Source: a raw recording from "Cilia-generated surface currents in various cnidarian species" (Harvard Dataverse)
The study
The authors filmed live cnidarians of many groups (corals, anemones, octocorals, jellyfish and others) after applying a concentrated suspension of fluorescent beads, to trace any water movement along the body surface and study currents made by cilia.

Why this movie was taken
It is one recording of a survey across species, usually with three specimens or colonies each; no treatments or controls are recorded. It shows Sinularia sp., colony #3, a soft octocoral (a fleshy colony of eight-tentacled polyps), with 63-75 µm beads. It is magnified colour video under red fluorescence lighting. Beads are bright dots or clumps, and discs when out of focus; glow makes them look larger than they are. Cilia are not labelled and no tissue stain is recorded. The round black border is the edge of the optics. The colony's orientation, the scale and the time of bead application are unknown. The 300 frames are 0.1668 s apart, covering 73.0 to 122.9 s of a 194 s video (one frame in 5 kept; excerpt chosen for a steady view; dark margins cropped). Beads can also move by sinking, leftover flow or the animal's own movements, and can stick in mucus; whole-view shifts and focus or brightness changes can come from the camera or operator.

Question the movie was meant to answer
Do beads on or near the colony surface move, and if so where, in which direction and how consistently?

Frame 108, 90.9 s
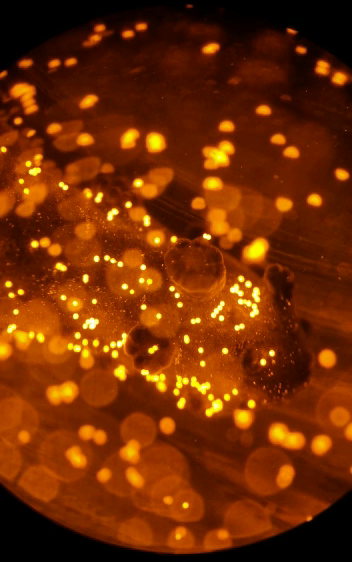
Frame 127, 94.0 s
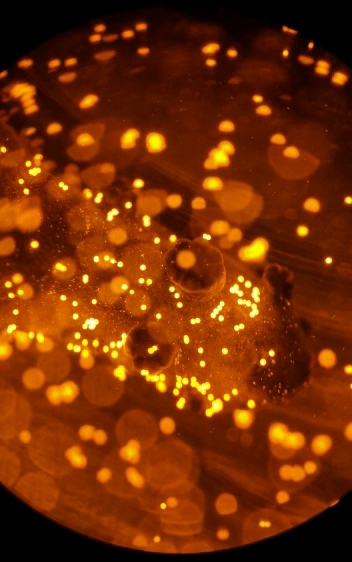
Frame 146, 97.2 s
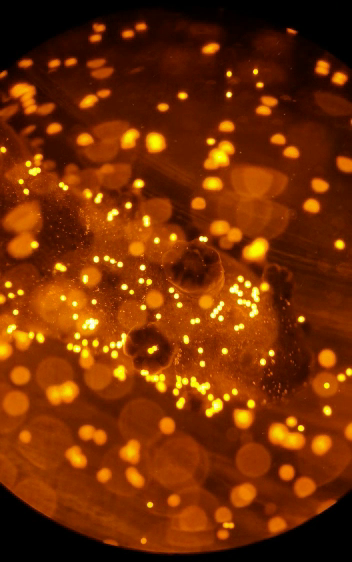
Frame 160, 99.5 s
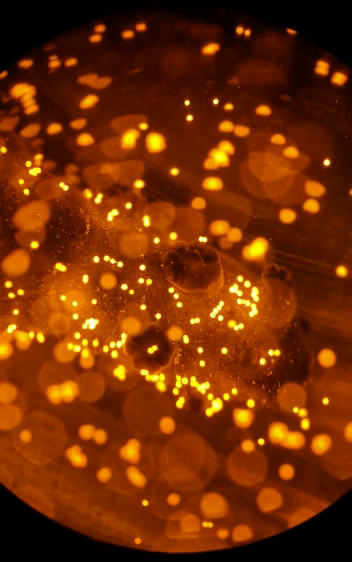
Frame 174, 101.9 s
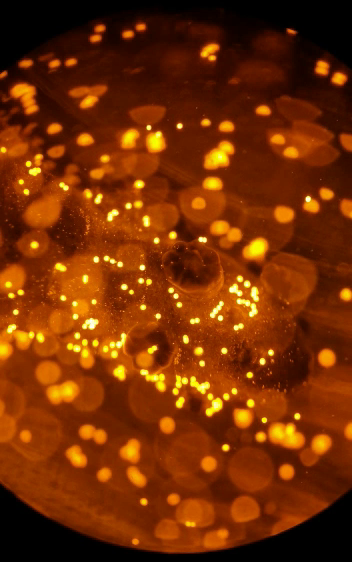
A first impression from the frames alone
Beads seem to rise off the colony and pass from the inward stream into the outward one. Seen: a bright, blurred bead or clump moves inward over the tissue until about 94 s, nearly stalls at about 95-98 s, then turns and moves outward across the flank until 122.9 s. Its disc is clearly broader after the turn. A second, fainter disc seems to stall and turn nearby at about 99-113 s, and a pale pair does something similar at about 81-92 s. Inference: over opaque tissue, more blur means farther above it if focus is on the tissue, so these beads climb as they reverse. That would join the two opposed streams, which the notes treat as separate layers, into one rising loop above the colony. Rise against settling suggests local upwelling: lamp-driven convection, a residual eddy, or an outflow fed by cilia or a polyp. Track identity rests on sampled frames.

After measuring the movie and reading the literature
Beads climb between two opposite currents over coral
In one film of a soft coral, at least ten beads drifted inward, stalled, looked ever more blurred (probably because they rose) and drifted back outward in an opposing upper stream; this is most likely slow overturning of the dish water and not a current made by the coral, but the cause was not tested.

What decides the cause could not be run: there is no inert model, lamp control, ciliary arrest, side view or blur calibration. What follows is firm about motion and inferential about height and cause.

The first reader suspected that beads leave the inward stream, rise and return outward. A full-rate search found 13 reversing discs, all turning from inward to outward with growing blur and none the other way. Inspection confirmed one continuous disc through the turn in 10 of 13; three lie in crowds. Only five of the ten turn over tissue, where blur can be read as height, and one of these barely grew. The reader's lead clump is a weaker example: several overlapping discs, whose later course I could not track. A fainter disc the reader noted, bead D, turns cleanly over tissue.

The turns fit an ordered structure. Inward speed falls with blur and changes sign, in every quarter of the movie and with the same sign of correlation in 18 of 18 local windows. Stuck beads stay in focus. Because tissue is opaque and in focus, the inference is a slow stream near the colony, an opposed one above it, and beads climbing between them. In the upper region there is no growth trend, so a closed loop is not shown.

Does the animal drive it? Probably not. Both streams continue over bare dish. Of two other colonies, neither repeats the rising form: colony #2 has two tracked turns in which discs sharpen, apparently sinking, and colony #1 has none. The source reports that Sinularia lacks surface currents and extending surface cilia. Passive circulation in 1-2 cm of water is the simplest account, at about 80%; whether heat, the free surface or pipetting drives it is unknown. 

'Local upwelling' is only partly supported. A slightly buoyant bead crossing the shear would also turn. Disc growth differs twofold between regions, which one uniform rise rate does not explain, but bead densities may vary.

The nearest paper opened is the source, PMC13111671; the passages read do not describe this flow. Published coral vortices are far smaller and ciliary. What remains new is a description from one movie, useful as a caution: orderly bead streams and clean reversals can appear over an animal reported to have no surface current, so in-plane tracks need depth information and an inert control before they are called ciliary.

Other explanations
The first two are about the drive of the horizontal streams, the third about the climb, so they are not exclusive.
1. Left-over pipetting eddy (about 20%, within the 80% passive figure): lower-stream speed shows no clear decay (1.90, 2.44, 1.92, 1.68 px/frame by quarter), but the last value is the lowest, 50 s is short, and application time is unknown.
2. Coral-made flow: gastrovascular or polyp outflow, or tissue-driven convection (about 7%). Against: extent over the dish; no surface cilia in the source. No polyp-centred flow test was run.
3. Buoyant or drifting beads crossing a horizontal shear, without local upwelling (about 25% as main cause of the climb). For: drift alone suffices to make a bead turn, and salinity was adjusted to near-neutral buoyancy. Against: disc growth differs between colony (median 0.057, n=47) and lower region (0.121, n=43; p=3e-5), which one uniform rise rate would not give; the source speaks of sedimentation; colony #2 beads seem to descend. Bead-to-bead density differences remain possible.
4. Swapped identities: excluded by eye for 10 of 13 tracks through the turn, not for 3 of 13, the clump, or the late part of 425.
5. Focus drift: unlikely in the main movie; not excluded by measurement in the others.
6. Beads sinking below focus: excluded over opaque tissue, not over bare dish.

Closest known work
Nearest: PMC13111671 (passages opened). Same recordings; reports that Sinularia has no surface currents. Left as new: only the description of a blur-resolved two-layer background flow, with beads crossing it, in one colony's movie.
PMC7200650 (passages opened): vortices of 200-500 um over Porites lutea, lost when cilia are arrested. Same: opposed limbs with upward transport. Differs: ciliary, much smaller, side view with control.
PMC13319206 (passages opened): ciliary vortices and upward flow on black corals; ciliated animals, PIV.
PMC12377810 (abstract opening only): incoming and ejected flow of pulsating soft corals; muscle-driven.
PMC10038146 (abstract opening only): recirculation near gorgonians in imposed flow.
PMC9421390 (abstract opening only): 3D micro particle tracking; method only.
Searches for convection mistaken for ciliary flow returned nothing comparable.

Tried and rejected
Evidence against or inconclusive: no growth trend in the upper region (13 of 24), where outward discs of r 14-18 even shrink (-0.131 px/frame), perhaps because the optics clip them; the radius falls by about 3 px in the last detection of tracks 215, 322 and 327, where overlaps or fit jumps occur; contrast x r^2 is not constant for 251 and late 425 and falls about 20% late in 351; colony #1 has no reversal; sharpness test inconclusive in both other colonies.
Dome-or-bowl disc shape as a sign of depth: mixed (outward 42% bowl, 21% dome; static median -0.06), not used.
Waypoint tracking failed for much of C, late E, all of F and late A and D; only checked stretches are used.
A time-split script failed on a column error and was redone. The automatic overlay on the colony #2 sheet followed a stuck spot; turning discs there were seen by eye and tracked separately.
P values treat tracks as independent; fragments of one bead make them optimistic. Excerpting, averaging and projection: the excerpt (73-123 s of 194 s) was chosen for steadiness and may not represent the whole; one frame in 5 is enough to follow slow discs but aids swaps in crowds; sheets average 3 frames, tracking uses single frames. The view is a projection: alone it would make opposed streams overlap, but it cannot make one disc turn. A rising bead could shift radially from the optical axis; that was not calibrated, though the streams are nearly antiparallel across the field rather than radial.

